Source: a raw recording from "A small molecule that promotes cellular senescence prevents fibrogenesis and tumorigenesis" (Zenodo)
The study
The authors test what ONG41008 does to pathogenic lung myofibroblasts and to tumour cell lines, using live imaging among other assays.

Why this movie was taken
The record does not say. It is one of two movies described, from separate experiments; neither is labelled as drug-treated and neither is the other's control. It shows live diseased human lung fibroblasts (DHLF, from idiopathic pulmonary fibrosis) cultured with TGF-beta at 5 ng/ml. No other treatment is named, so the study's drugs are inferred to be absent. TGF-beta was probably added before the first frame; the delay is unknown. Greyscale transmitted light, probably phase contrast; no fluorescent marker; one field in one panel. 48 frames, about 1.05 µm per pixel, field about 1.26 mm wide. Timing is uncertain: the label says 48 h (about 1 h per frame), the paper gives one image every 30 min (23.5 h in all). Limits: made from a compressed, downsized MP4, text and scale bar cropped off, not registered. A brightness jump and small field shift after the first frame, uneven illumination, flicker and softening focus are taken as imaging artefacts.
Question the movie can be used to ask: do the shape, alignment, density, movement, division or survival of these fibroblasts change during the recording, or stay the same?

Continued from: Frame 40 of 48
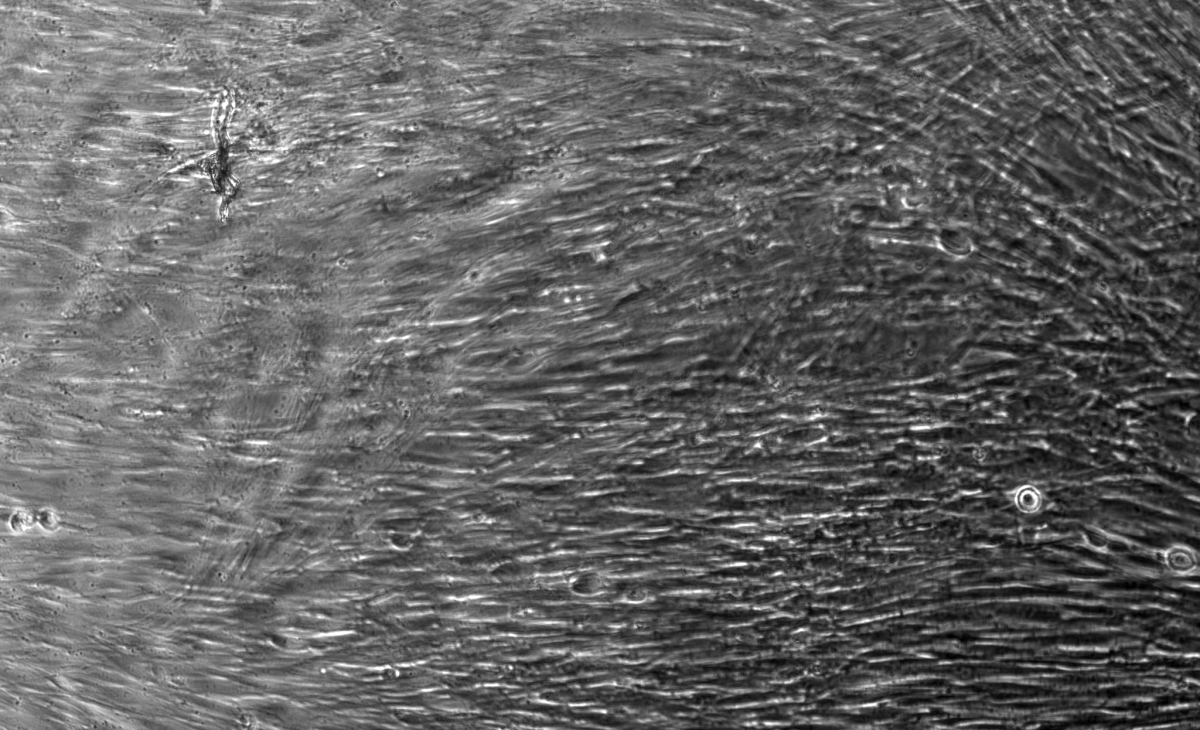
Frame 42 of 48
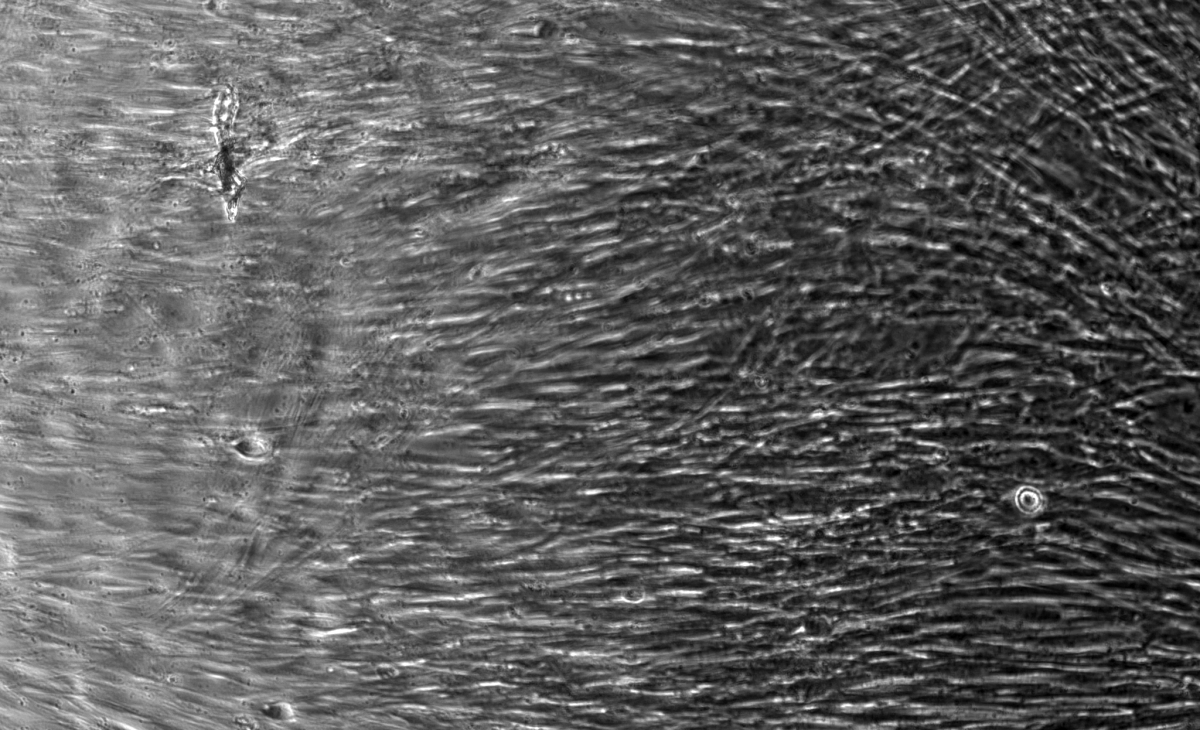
A fibroblast beside the steep bundle rounds up in place, and this is one of the clearest sequences so far. It begins as a slender outline in its lane, thickens after one frame into a dark-centred lens with tapering ends, then becomes a shorter, refractile body about 35 µm long. Such steady drawing-in shows that a resident cell is rounding, not a loose one settling; it could be entering mitosis or dying, as no daughters are visible yet.

The pair at the left edge disappears within one frame, leaving a slender, dark outline that then fades, with no gap. Daughters re-adhering and flattening would do this, which strengthens the case for division there.

The oval in the central lower lanes gives way to an elongated outline, then is lost; the one beside the crossing domain lasts one frame longer. Neither yields a clear pair. The ringed body near the right edge is replaced by slender outlines, as a respreading resident cell would be, while the persistent one still does not divide. The sheet's alignment holds.

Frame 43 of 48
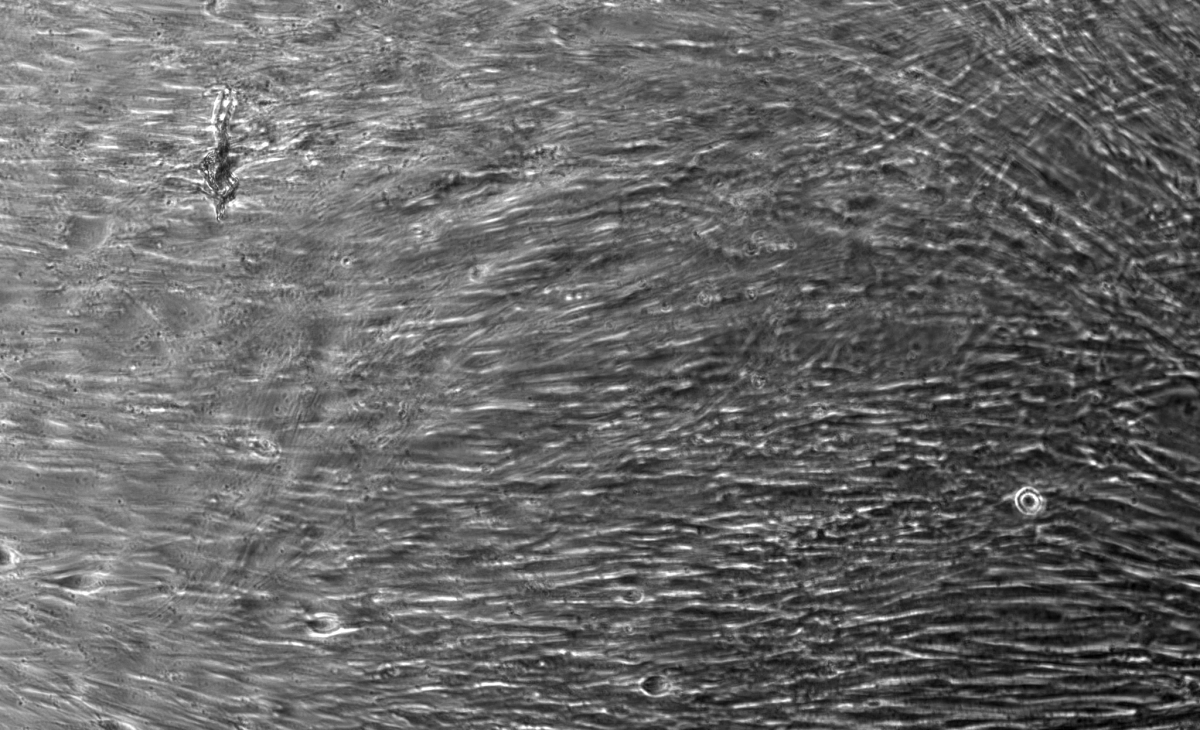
Resident fibroblasts keep drawing in their bodies one at a time, and this interval adds another traceable case. Below the steep bundle, a cell that was a bright, slender streak in its lane is now a dark-centred lens with one tapering end still stretched along its neighbours' axis. That favours an attached cell losing its spread shape over a settling body, as in early mitotic rounding, though a dying cell could start the same way. Similar ovals appear in the lower central lanes and near the left edge.

The cell beside the bundle, caught rounding in the last note, has already lost its smooth outline and is now a lumpy cluster of small bodies in the same place, with no gap. Cytokinesis or blebbing would fit; I cannot resolve two daughters, so death remains possible. The rounded body at the lower left flattens to faint, dark outlines without a clear pair.

The ringed body persists undivided. The crossing cells look softer, but contrast drops there and their arrangement does not change over this single interval.

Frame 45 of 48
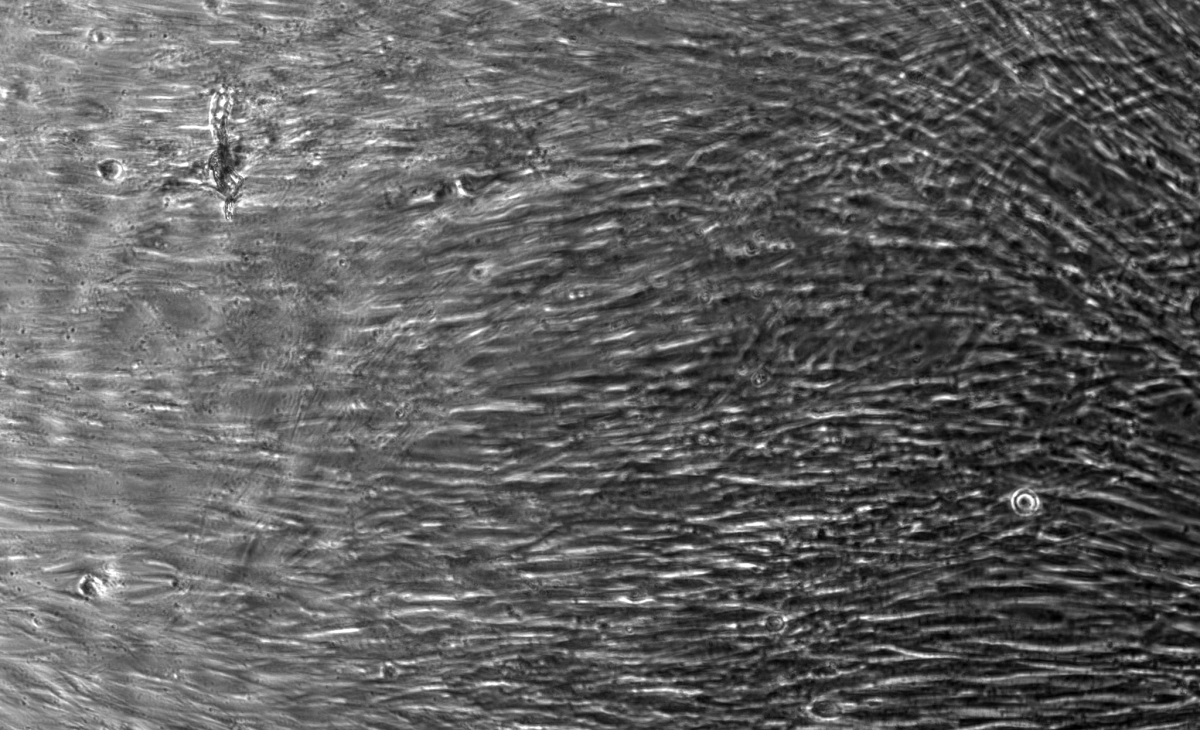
The fibroblast below the steep bundle probably completes division, giving one of the movie's most continuous sequences: the streak that drew into a tapered lens is now replaced by two touching bodies, about 23 µm apart along the lane. One frame later both are gone, leaving slender outlines and no gap. Mitosis with rapid re-adhesion explains this better than death, although each daughter cannot be traced.

Near the left edge, the other tapered cell also came from the sheet. It rounds fully into a dark-centred body, then becomes irregular and granular, with a lumpy refractile mass against it. Oblique cytokinesis or blebbing death could do this. The round body at the very edge and the lower central oval vanish without a clear pair.

Rounded bodies now appear around the tethered granular patch and in the upper lanes, so turnover continues elsewhere. The persistent ringed body remains undivided. The crossing cells sharpen again, and they now form mostly one set of oblique, curved lanes, where two sets crossed at the start. Contrast still flickers, but the new arrangement survives it, so real sorting is likely.

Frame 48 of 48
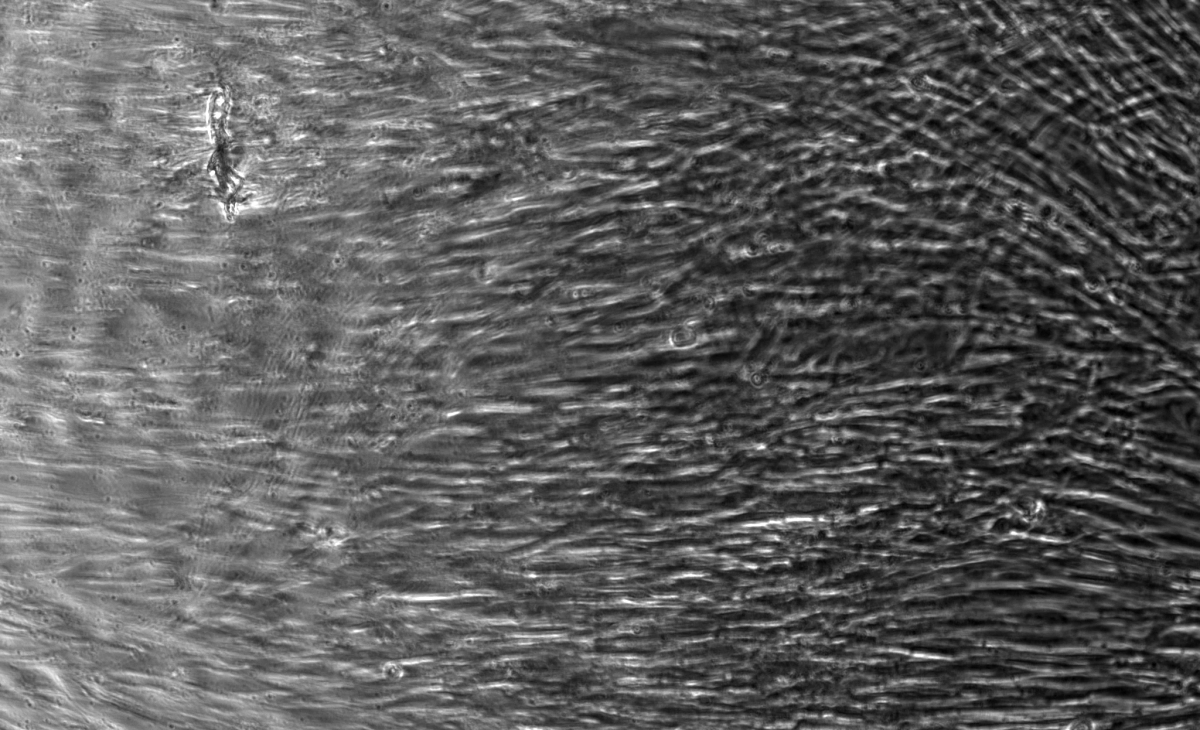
The long-lived rounded cell in the right-hand lanes probably dies: it keeps its rings for one more frame, then turns lumpy and granular, and finally leaves a loose cluster of small bodies where it lay. Blebbing and fragmentation after so long without daughters fit death better than late division, and count against a merely loose body.

Other cells still divide. At the lower edge, an oval becomes two touching bodies about 16 µm apart, which flatten one frame later, as respreading daughters would. Beside the crossing domain, a dark oval becomes two touching bodies, then slender outlines. Near the tethered patch, a round cell gives way to two separated bodies that also flatten. A streak in the central lanes is now drawing into a compact oval. The lumpy body near the left edge disappears, its fate unresolved.

By the end, the early openings have largely closed and the sheet never retracted, although its lanes have drawn together by a few per cent along their length. Its order has increased: the crossing domain forms mostly one set of oblique lanes, and lane-parallel cells occupy the steep bundle's place, with only faint steep strands beneath. Without an untreated control, none of this can be assigned to TGF-beta.

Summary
These lung fibroblasts behave as a crowded, aligned sheet that divides, fills its gaps and becomes more orderly. Times assume 30 min or 1 h per frame.

Early on, lanes slide past one another, neighbours part and openings widen (frames 2-7; 0.5-3 or 1-6 h). By frame 12 (5.5 or 11 h) most openings are closing, so this was not general retraction. Local movement falls from about 2.5 to 0.85 µm per frame, mostly by frame 8. Resident cells then round up one by one. In at least twenty places a rounded or tapering cell gives way to two bodies that flatten within a frame or two, probably mitosis with rapid re-adhesion. Compact bodies peak at roughly 18 in frame 32 (15.5 or 31 h); five sites hold new pairs in frame 33, and only a few compact bodies remain by frame 34. One long-rounded cell probably dies by frame 48 (23.5 or 47 h).

Meanwhile orientation sorts slowly. Alignment in the crossing domain rises from about 0.57 to 0.89 (1 is perfect), the steep bundle gives way to lane-parallel cells, and central cells turn about 10° towards the main axis. Blurring early frames does not imitate this, but a change in the layer in focus could contribute. TGF-beta's contribution is not shown.

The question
The movie answers it largely. Individual shape changes clearly, by rounding and respreading, while most cells stay elongated. Alignment increases (frames 2-36), then holds. Density shows no obvious loss: the lanes draw together by about 4% along their length and 1% across, a small compaction that uneven focus could bias. Cells slide along their lanes and slow down. Division is probable in many places (for example frames 11-13, 19-21, 26-28, 32-34, 38-40, 43-48), but without a cell count the rate is unknown. Survival is mostly maintained, with two probable deaths: the granular cell in the upper lanes (frames 24-34) and the ringed one (frames 46-48). Without a control, no change can be assigned to TGF-beta.

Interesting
1. The sheet loses its misaligned regions (frames 2-36). Cells may be resolving alignment defects by turning, sliding or being overgrown by a lane-parallel layer; faint steep strands under the last frames favour some overgrowth. Confidence is moderate that order rises and low on how. In other cell layers, ordering proceeds by paired defects annihilating (flow-driven endothelium, PMC12518141). Focal stacks and sparse nuclear labelling, with and without TGF-beta, would test this.

2. Rounding and division come in a brief wave (frames 28-34). Partial cell-cycle synchrony, perhaps after plating or a medium change, is the likeliest reading, since several rounded cells became pairs together; a shared disturbance could add to it. The wave is fairly secure, its cause is not. FUCCI and a histone reporter, with staggered TGF-beta addition, would separate these.

3. One cell is ringed and round from about frame 30, and a dark disc probably belonging to it lies there from about frame 21. It fragments by frame 48, so it stays rounded without visible daughters for at least 8 or 16 h and perhaps 13 or 26 h. Failed mitosis followed by death is possible; a cell dying for another reason is the alternative. Confidence is moderate for death and low for arrest. Chromosome and caspase reporters would decide.

